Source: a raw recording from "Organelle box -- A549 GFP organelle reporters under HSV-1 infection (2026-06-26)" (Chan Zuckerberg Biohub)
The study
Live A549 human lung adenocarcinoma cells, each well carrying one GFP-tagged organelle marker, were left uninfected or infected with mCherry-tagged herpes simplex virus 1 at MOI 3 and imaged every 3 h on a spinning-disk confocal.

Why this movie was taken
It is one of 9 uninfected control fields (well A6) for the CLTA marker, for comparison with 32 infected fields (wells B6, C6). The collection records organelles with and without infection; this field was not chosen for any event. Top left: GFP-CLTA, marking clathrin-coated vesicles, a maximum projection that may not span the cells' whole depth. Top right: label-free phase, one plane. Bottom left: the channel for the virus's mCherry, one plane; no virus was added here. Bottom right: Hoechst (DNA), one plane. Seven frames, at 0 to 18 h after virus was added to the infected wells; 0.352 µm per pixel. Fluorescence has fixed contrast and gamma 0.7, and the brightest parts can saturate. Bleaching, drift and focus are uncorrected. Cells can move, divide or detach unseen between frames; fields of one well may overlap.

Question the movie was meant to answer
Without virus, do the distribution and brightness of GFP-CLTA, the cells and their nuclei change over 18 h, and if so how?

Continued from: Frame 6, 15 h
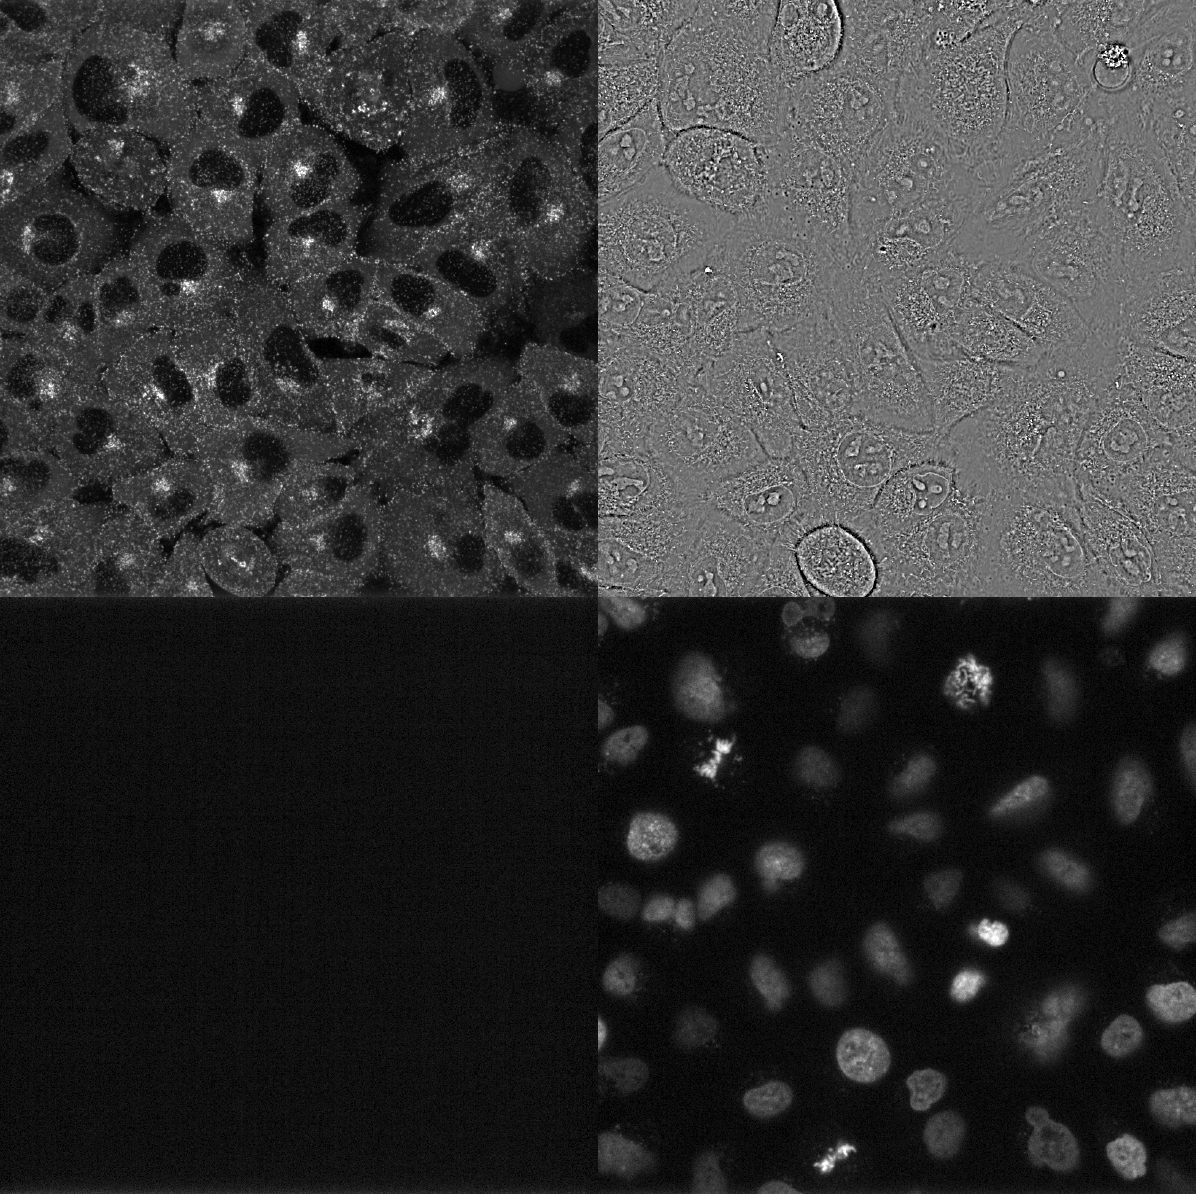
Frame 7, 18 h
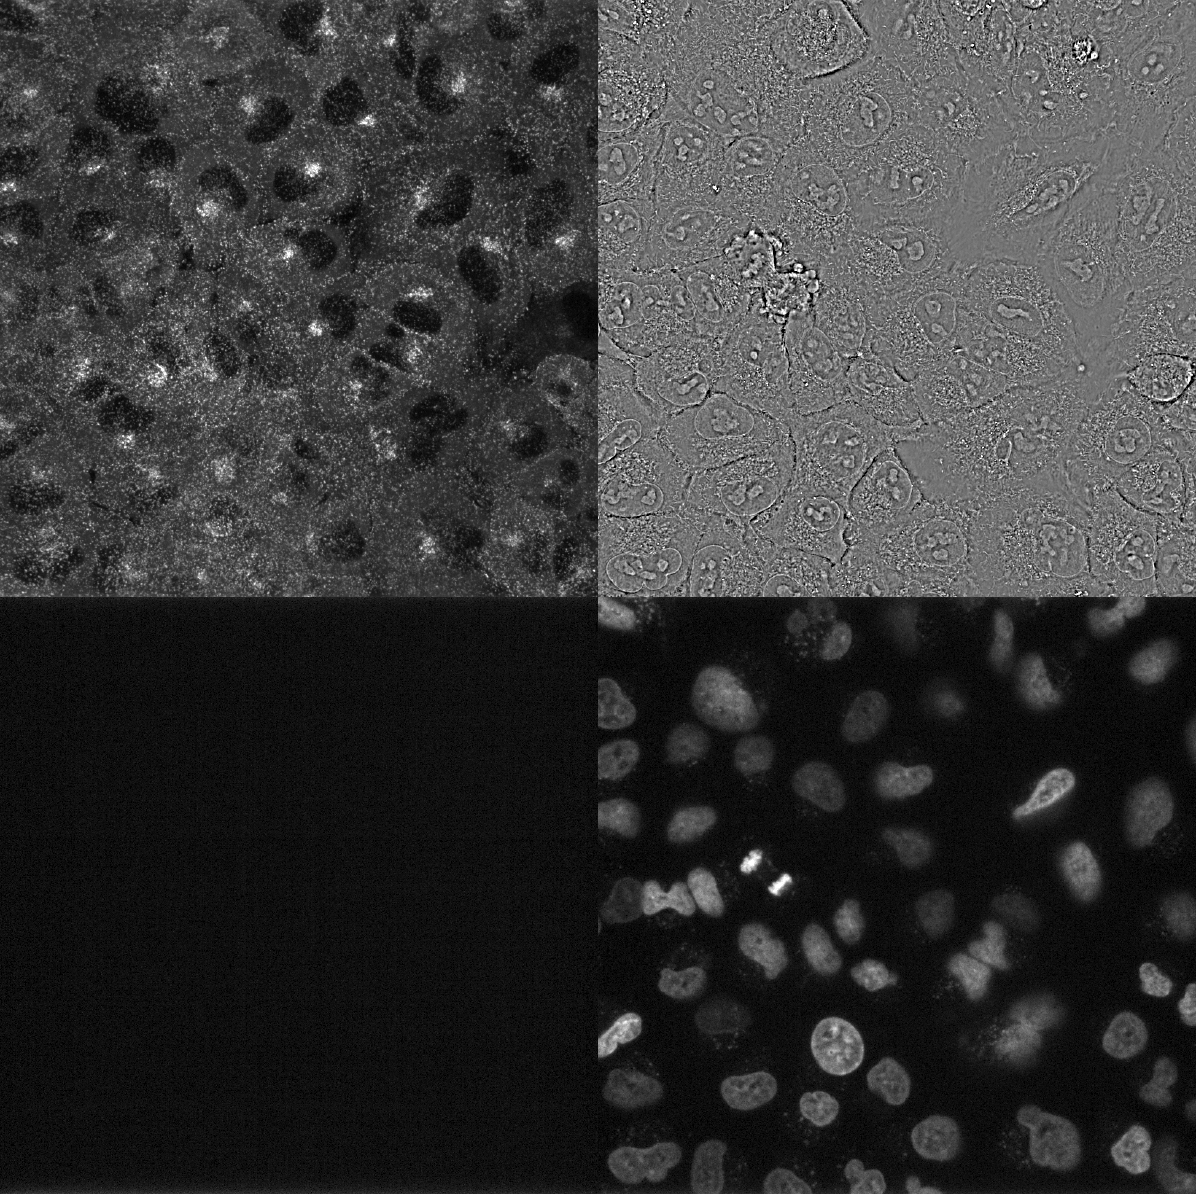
Division continues as the layer fills, and one cell is now in late anaphase or early telophase. Two bright, parallel chromosome masses have moved about 13 µm apart, and the cell's rough, blebbing outline in phase fits cortical contraction relaxed by small membrane blebs. It probably came from the nucleus with a small side bud that lay in this spot, still in interphase, at 15 h. No compact GFP-CLTA cluster stands out in it.

The irregular-plate cell has apparently become two spread daughters with oval nuclei, so its stray chromosome pieces did not block division, though missegregation cannot be excluded. Likely daughters also replace the lower metaphase cell, and a new small pair appears at the outer edge. The prometaphase cell is gone, its daughters uncertain. The compact central pair has enlarged and dimmed as chromatin decondensed.

GFP-CLTA puncta look finer and denser, and nuclear shadows are suddenly weaker: GFP over nuclei rises from about half to about 70% of the cytosolic level. The same look comes and goes between frames in a neighbouring uninfected field, so it probably reflects projection depth, perhaps nearer the basal membrane; this is not evidence of more coated pits. Juxtanuclear clusters persist in many cells and mCherry stays dark: the baseline is proliferation and crowding, with transient clathrin redistribution at mitosis.

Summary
Clathrin assembles on the plasma membrane for endocytosis and on trans-Golgi and endosomal membranes for sorting. In these uninfected A549 cells, GFP-CLTA kept both expected patterns throughout: scattered puncta, probably coated pits and vesicles, and a juxtanuclear cluster, probably Golgi–endosomal clathrin. Individual coats turn over too fast for three-hour sampling, so a steady pattern reflects balanced assembly and disassembly.

The cells themselves changed greatly. At 0–3 h they were subconfluent and reshaping. Small paired cells implied divisions by 6 h and probably by 3 h, and a prometaphase cell confirmed mitosis at 9 h; its two daughters were present by 12 h, each with a compact cluster. Three mitotic cells were caught at 15 h and a late anaphase or early telophase cell at 18 h. The usual cluster was missing in the prometaphase, 12 h metaphase and anaphase cells, but bright remnants stayed beside the chromosomes in the 15 h mitotic cells, so the pool breaks up to differing degrees at division and regathers afterward. Spreading, migration and division narrowed the gaps by 9 h and nearly closed the layer by 15 h. One cell, already compact and granular at 0 h, apparently died by 6–9 h.

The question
The movie answers this largely, for one field. Interphase GFP-CLTA distribution shows no clear progressive change from 0 to 15 h; clear redistribution accompanies mitosis (9, 12, 15 and 18 h). Visible nuclei roughly double over 18 h, and GFP-positive cells go from covering about half the field to nearly all of it (compare 0, 9 and 15 h), although movement into the field also contributes. Most nuclei remain intact, with lobed ones present from the start, and mCherry stays dark.

Cytosolic GFP-CLTA stays within about 10% of its starting level to 15 h, and puncta keep a similar density. The juxtanuclear clusters dim by about 10%, and by more in three other control fields; bleaching, smaller daughter cells or depth could explain this. The finer puncta and weaker nuclear shadows at 18 h probably reflect projection depth, since a neighbouring control field shows them coming and going. Saturated area is very small, but bleaching and focus are uncorrected, and three-hour gaps hide mitotic timing.

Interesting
1. Coarse GFP-CLTA spots at 15 h surround condensing chromosomes in a still-spread cell, while two other mitotic cells keep bright spots at their plates. Golgi–endosomal clathrin may therefore break up before full rounding yet remain as pieces in metaphase. I am moderately sure of the spots, less of the membrane's identity, because clathrin also binds the spindle (PMC7875487). Imaging every few minutes with Golgi, AP1 and tubulin markers would test this.

2. Lobed nuclei, perinuclear Hoechst specks and stray chromosome pieces beside a 15 h plate could reflect chromosomal instability. That cell had a multilobed nucleus from 0 h, and a probable daughter of another division has a budded nucleus at 12 h that looks dumbbell-shaped by 18 h. The lobed nuclei are clear, but a link to missegregation is speculative; specks could also be mitochondrial DNA, dye in lysosomes or mycoplasma. Lamin and centromere staining, a mycoplasma test and H2B imaging without Hoechst would separate these.

3. A cell bordering the large gap carries a curved GFP-CLTA cluster on the gap-facing side of its nucleus from 3 to 9 h, and a second cell at the gap edge does so at 9 h. This could be Golgi polarisation toward free space, as in other migrating cells. Confidence is low with two cells; a scratch assay scoring Golgi and centrosome angles would test it.

